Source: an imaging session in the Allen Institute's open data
# A repeated film shifts activity between inhibitory cells in visual cortex, and a new film shifts it back

A mouse watched the same 81-second film twenty times in a row. Averaged together, the inhibitory neurons of its primary visual cortex hardly changed: their activity ended within about 3% of where it began. The average hid an exchange. One set of cells, most of them near the cortical surface, lost about a fifth of their signal. A smaller set, scattered across all depths, gained about a fifth. The exchange built up over 27 minutes, and when a different film appeared it was undone within about three seconds.

Recent visual experience therefore seems to change the balance among inhibitory cells much more than their average activity. The evidence comes from one session in one mouse, which had no task and received no reward.

## The cells and the experiment

Cortical inhibition comes from several families of neurons. Parvalbumin (PV) cells inhibit the cell bodies of excitatory neurons, and somatostatin (SST) cells inhibit their dendrites. Cells that make vasoactive intestinal peptide (VIP) mainly inhibit SST cells, which inhibit them in return (Millman et al., 2020, eLife). Layer 1, just under the surface, has its own inhibitory cells, which act on the outermost dendrites, where input from other brain areas arrives. Moving activity from one family to another can thus change which inputs an excitatory neuron responds to.

In this five-month-old female, the calcium indicator jGCaMP8s was targeted to all inhibitory families, with nothing to tell them apart. A two-photon microscope followed 447 cells at eight depths from 42 to 317 µm, roughly from layer 1 to the top of layer 4, about eleven times a second. Unless stated otherwise, a cell's signal is its fluorescence as a percentage of its own average during running, and changes are in points on that scale.

This was a passive viewing session within a learning study. The mouse saw 28 films once each over 26 minutes, then the repeated film, then 27 more films once each over 24 minutes, with no gaps between them. "New" here means not shown earlier in the session; what the mouse had seen or learned on earlier days is unknown. It stood on a disc and ran for 69% of the time. Logged film times were two seconds ahead of the cortical responses, apparently because of an unlogged opening pause, and the times below are corrected for this.

## 1. Repetition drives two sets of cells in opposite directions

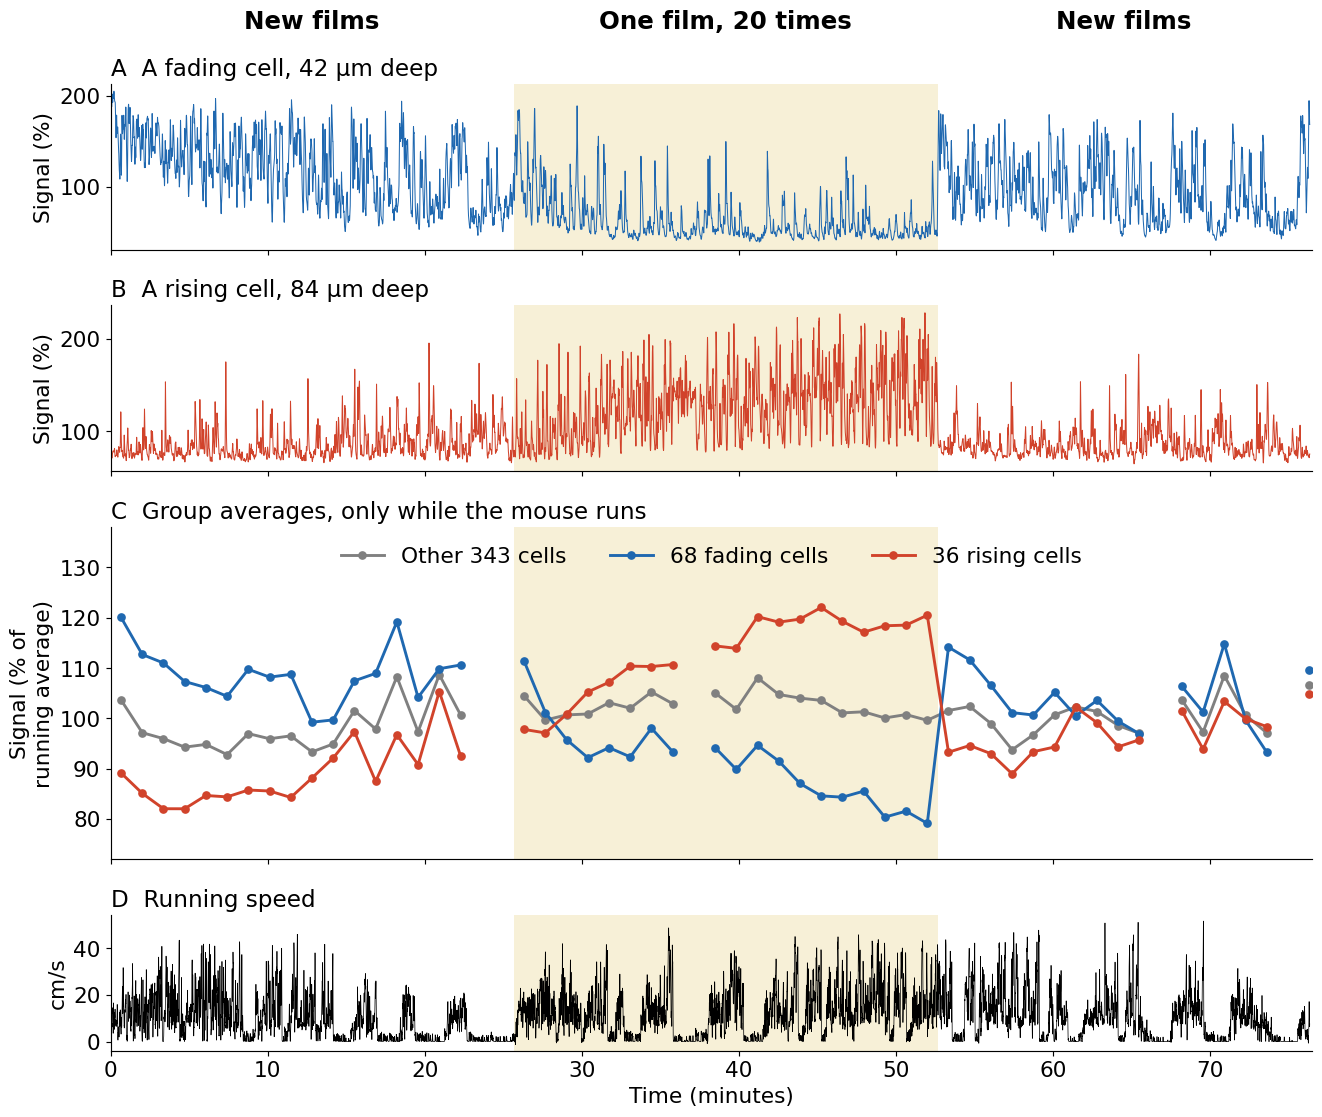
Over the twenty showings, 68 cells (15%) lost more than 15 points and 36 cells (8%) gained more than 15, comparing the same moments of the film and allowing for running speed. I call them fading and rising cells. They are the two ends of a continuum: the boundary is arbitrary, and the counts shift by a dozen or more depending on how running is allowed for. A cell's trend was nevertheless highly reproducible: trends from odd and from even showings correlated at 0.94 across cells.

Between the first three and the last three showings, fading cells went from 103 to 80 and rising cells from 99 to 119. The whole population went from 101 to 99. The gains offset only about half of the losses, and the average held largely because three quarters of the cells changed little. Single cells could change much more. The two in the figure, which are among the strongest, went from 93 to 52 and from 97 to 146.

The two sets followed different schedules. Fading cells dropped quickly over the first four showings, held roughly steady, and declined again after the thirteenth. Part of the first drop may reflect arousal, since the mouse began running during the first showing after a long rest. Rising cells climbed steadily until about the twelfth showing and then levelled off.

Each scene returned only once every 81 seconds, so whatever accumulated had to survive more than a minute of other images. General fatigue is unlikely, because it would not vanish with a change of film. A gradual change in the synapses that this film engages is a more likely cause, although those synapses need not be in the imaged tissue.

## 2. A new film undoes the change within seconds

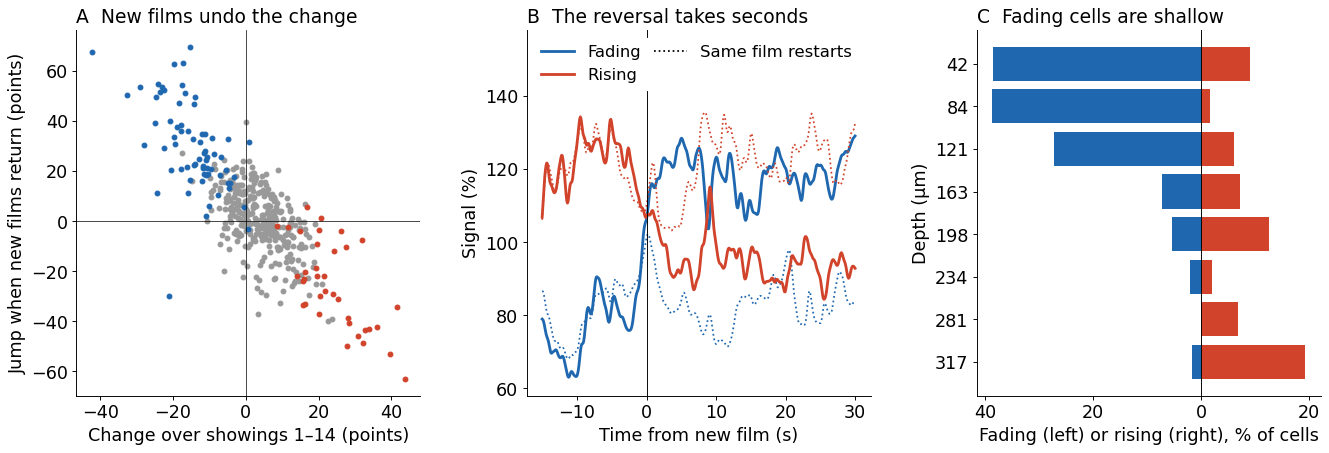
When new films resumed, 66 of the 68 fading cells went up and 34 of the 36 rising cells went down. Over the next four minutes the fading cells averaged 110 and the rising cells 94. Across all 447 cells, the change during the first fourteen showings predicted an opposite jump at this transition, with a rank correlation of −0.73, even though the two measures share no data. At 36 ordinary boundaries between new films, the same correlation was never more negative than −0.31.

The switch was fast. The two sets drew together in the closing seconds of each late showing, but parted again when the familiar film restarted. Three seconds after each of the last seven restarts, fading cells stood 21 ± 4 points below rising cells (mean and standard deviation). Three seconds into the new film they stood 26 points above them. This transition happened only once, during a burst of fast running, so its exact speed may depend on that burst and on the film's opening scene.

Several simpler explanations fail. While running, the mouse averaged 18 cm/s in the minutes both before and after the switch. At matched speeds of 10–20 cm/s, fading cells still went from 103 to 80 and back to 108. The difference also appeared during the few minutes of stillness, when rising cells stood at 99 in the repeated film and at 83–85 in new films. Bleaching cannot reverse in seconds, and the focus drifted by no more than 1.5 µm. The mesh of fibres surrounding the cells changed by less than 3 points on average, and without correction for its glow the two sets still lost 16 and gained 10 points. Nor was the repeated film unusual at first: on its first showing, the balance between the two sets lay near the middle of the range for 44 new films with enough running to compare. From the fourth showing on, it lay below that entire range.

Two cautions remain. A slower trend ran through the whole session, with rising cells averaging 87 in the opening films and 96 in the closing ones. Within each block of new films they climbed about 12 points, roughly half as much as during repetition, so it is the abrupt reversal that ties their rise to the repeated film. Pupil size and gaze were also not examined. A general loss of alertness fits poorly, however, because the mouse ran faster in late showings and most cells that follow running kept their level.

The cells had evidently kept their capacity to respond as before. Most of their altered state was expressed only while the familiar film was on the screen, as expected of a stimulus-specific memory or a long-lasting, stimulus-specific adaptation.

## 3. Fading cells are shallow, while rising cells are burstier and less moved by running

Fading was concentrated near the surface. It occurred in 59 of 172 cells (34%) at depths of 42–121 µm, but in only 2 of 164 cells at 234 µm or deeper. The average of all those shallow cells fell from 101 to 92, so near the surface the losses went largely unbalanced. Rising cells occurred at every depth. They were most common at 317 µm but showed no clear gradient: 27 of the 36 lay at 163 µm or deeper, where chance would put 22. Median depths were 84 µm for fading cells, 198 µm for rising cells and 163 µm for all cells.

The sets also differed during the new films, which played no part in defining them. Running raised the typical fading cell by 38%, much like its shallow neighbours, and the typical rising cell by only 9%. Rising cells concentrated more of their activity in occasional peaks, with a skewness of 1.0 against 0.5 for fading cells and for the rest. Most strikingly, the two sets did not fluctuate together. During running, their average signals correlated at −0.12, whereas random groups of the same sizes and depths typically correlated at +0.83.

Other work suggests who these cells might be. In mice trained on a set of images, VIP cells are driven by novel images and suppressed by familiar ones (Garrett et al., 2020, eLife). SST cells in layer 4 become more active as a grating grows familiar over days (Hayden et al., 2021, Journal of Neuroscience). In auditory cortex, SST cells tightly control the sensory responses of layer 1 interneurons (Abs et al., 2018, Neuron).

My guess is that many rising cells are SST cells, and that they increasingly suppress a mixture of VIP and layer 1 cells, although fading VIP cells could equally be releasing the SST cells. Either way, an exchange usually studied over days would be well under way within half an hour. The match is imperfect. Four rising cells lay at 42 µm, where SST cell bodies are rare. Hayden and colleagues also found that layer 4 PV cells lose activity with familiarity, yet strong fading was almost absent from the deepest planes here. That part of the change may need more time.

## 4. Some scenes change more than others, and the mouse changes too

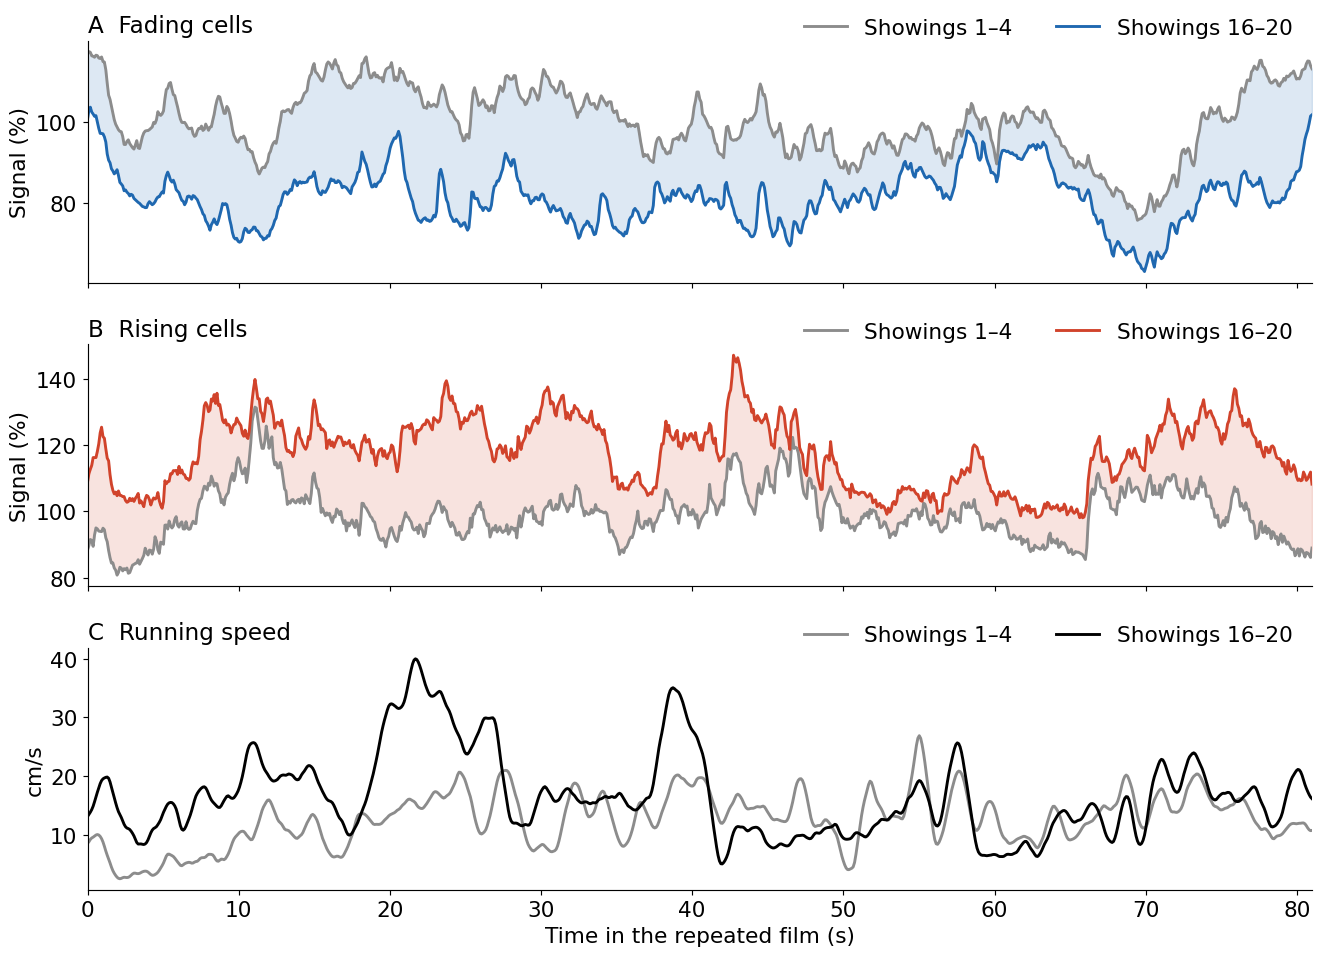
The exchange was uneven along the film. In a strongly affected stretch, from 12 to 36 seconds, fading cells lost 24% of their early signal and rising cells gained 25%. In a weakly affected stretch, from 48 to 70 seconds, they lost 10% and gained 10%. I picked these stretches by eye, but the contrast appeared in both odd and even showings.

If rising cells inhibit fading cells, their gains should mirror the losses moment by moment. The two profiles, taken from separate showings, did correlate at −0.49. One film contains few independent scenes, however, and about 6% of arbitrary time shifts matched as well. The mirror image is suggestive only.

Unexpectedly, the mouse's running was also tied to the film, and two sprints grew with repetition. Between 19 and 24 seconds it averaged 15 cm/s in the first four showings (18 leaving out a rest) and 33 cm/s in the last five, and a second sprint grew near 39 seconds. The tie itself was present early. In showings spent mostly running, speed profiles correlated at 0.31 in the first half of the series and at 0.36 in the second, a difference within chance.

The main sprint fell within the stretch where the cells changed most. Running is unlikely to have caused the fading, since running excites those cells, and the contrast between stretches remained after allowing for speed. Perhaps certain scenes are more readily learned, and both the circuit and the behaviour reflect this. Without the film's images I cannot say what distinguishes them.

## 5. Running recruits most inhibitory cells, and even a small movement lifts them

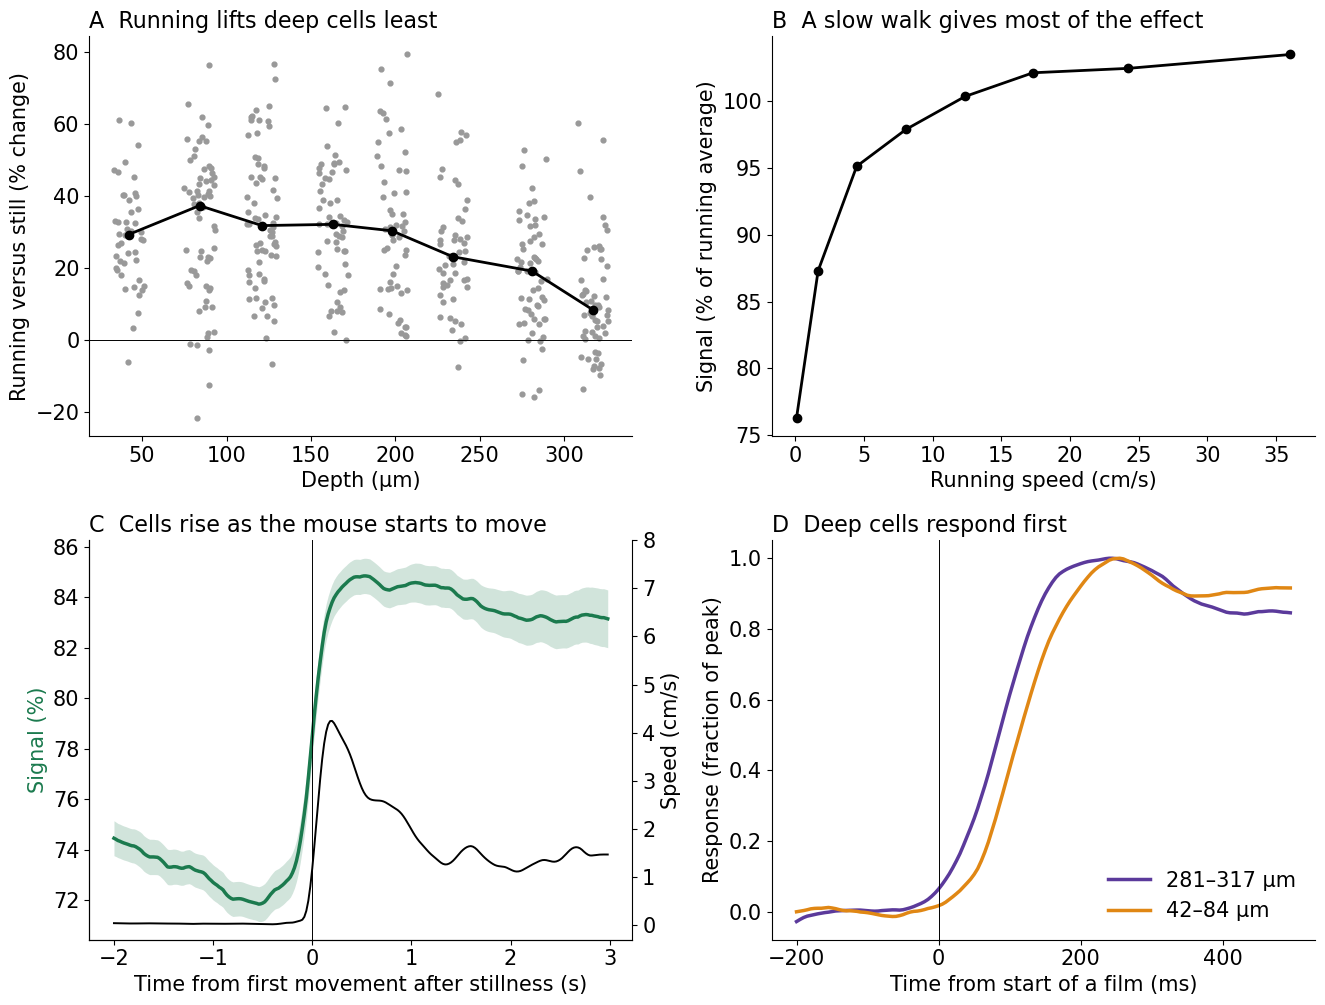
Running raised the signal of 384 cells (86%) beyond what time-shifted comparisons allowed. The median change across all cells was +26%. It was 29–37% in each of the upper five planes and fell to about 10% at 317 µm, where the optical signal was also poorer. Each cell's response was a stable trait, correlating at 0.89 between the opening and closing films. Sixteen cells appeared to be suppressed, but only five remained so without correction for surrounding fluorescence, so true suppression was rare.

The cells mainly reported whether the animal was active. Those excited by running stood at 77 at rest, 95 at a slow walk of 3–6 cm/s, and only 104 above 30 cm/s. On 95 occasions the mouse stirred after at least three seconds of stillness, typically at under 3 cm/s, and only six of these movements grew into a run. The cells nevertheless jumped from 72 to 84, reaching the halfway point within a tenth of a second of the movement's start. About nine in ten sustained runs were preceded by small movements, so the cells were usually partly active by the time a run began. Across 13 stops, they took about six seconds to complete nine tenths of their fall.

A prompt rise with any movement, saturation at low speed and a slow decline suggest a signal of movement or arousal, possibly carried by acetylcholine or noradrenaline, although slow calcium clearance contributes to the decline. The breadth of the effect agrees with the finding that running raises VIP, SST and PV activity together during visual stimulation (Pakan et al., 2016, eLife). Running and repetition thus act differently on this circuit. Running lifts nearly all the cells, whereas repetition redistributes activity among them.

## 6. Inhibitory activity is dense, yet it identifies each second of the film

All but two of the 447 cells followed the repeated film more reliably than chance. The typical cell's average responses on odd and even showings correlated at 0.92. On a held-out showing, the film accounted for a median 38% of a cell's variance and running speed for 13%.

These cells were seldom quiet. Counting only peaks well above the noise, the typical cell produced 7.5 calcium transients a minute, each about 1.7 seconds wide and about 50% of baseline fluorescence in height, on top of continuous fluctuation. Such transients probably reflect episodes of faster firing, not single spikes. On a sparseness scale where 0 means equal activity in every second of the film and 1 means activity in a single second, the median cell scored 0.36. Only three cells had strongly peaked activity, with a skewness above 2, although very quiet cells could have been missed.

Dense activity did not mean identical activity. The film responses of two cells typically correlated at only 0.18. The population pattern identified which of the 81 seconds was on the screen in 97% of held-out cases, against 1.2% by chance. Accuracy was 99% during running and 84% at rest, and twenty randomly chosen cells reached 71%. Repetition left this code almost intact: responses from the first four showings still identified 96% of the seconds in the last four. Each inhibitory cell probably pools a somewhat different set of excitatory inputs, which would make it broadly active but still distinctive.

## 7. Deep cells respond first

The cut to a new film raised the signal of 218 cells (49%) and lowered it in only five, averaged over 54 cuts. Cells at 281–317 µm reached half of their peak response after about 90 milliseconds, and cells at 42–84 µm after about 115 (panel D above). Both times depend on the two-second clock correction, but their difference does not. The 25-millisecond lead (95% interval 15–45) is shorter than one imaging frame and is visible only in averages. Scanning order cannot explain it, because these deep and shallow planes were recorded in simultaneous pairs.

This order fits visual input arriving from the thalamus in and near layer 4 and then spreading upward. Differences in calcium handling between cell types could also contribute. Together with the earlier findings, it suggests a division by depth. Deep inhibitory cells follow the image promptly and depend less on running, while shallow ones depend more on the animal's state and are far more likely to fade as a film becomes familiar.

## What remains open

Excitatory cells were not recorded, so the effect of the exchange on cortical output is unknown. A steady average calcium signal need not mean steady inhibition, because the families differ in their targets and in how much calcium accompanies each spike. The repeated film also never returned after the closing films. The session therefore cannot show whether new films erased its trace or simply failed to call it up. Showing it once more, and identifying the fading and rising cells by their genes, would test both the memory and the proposed circuit.

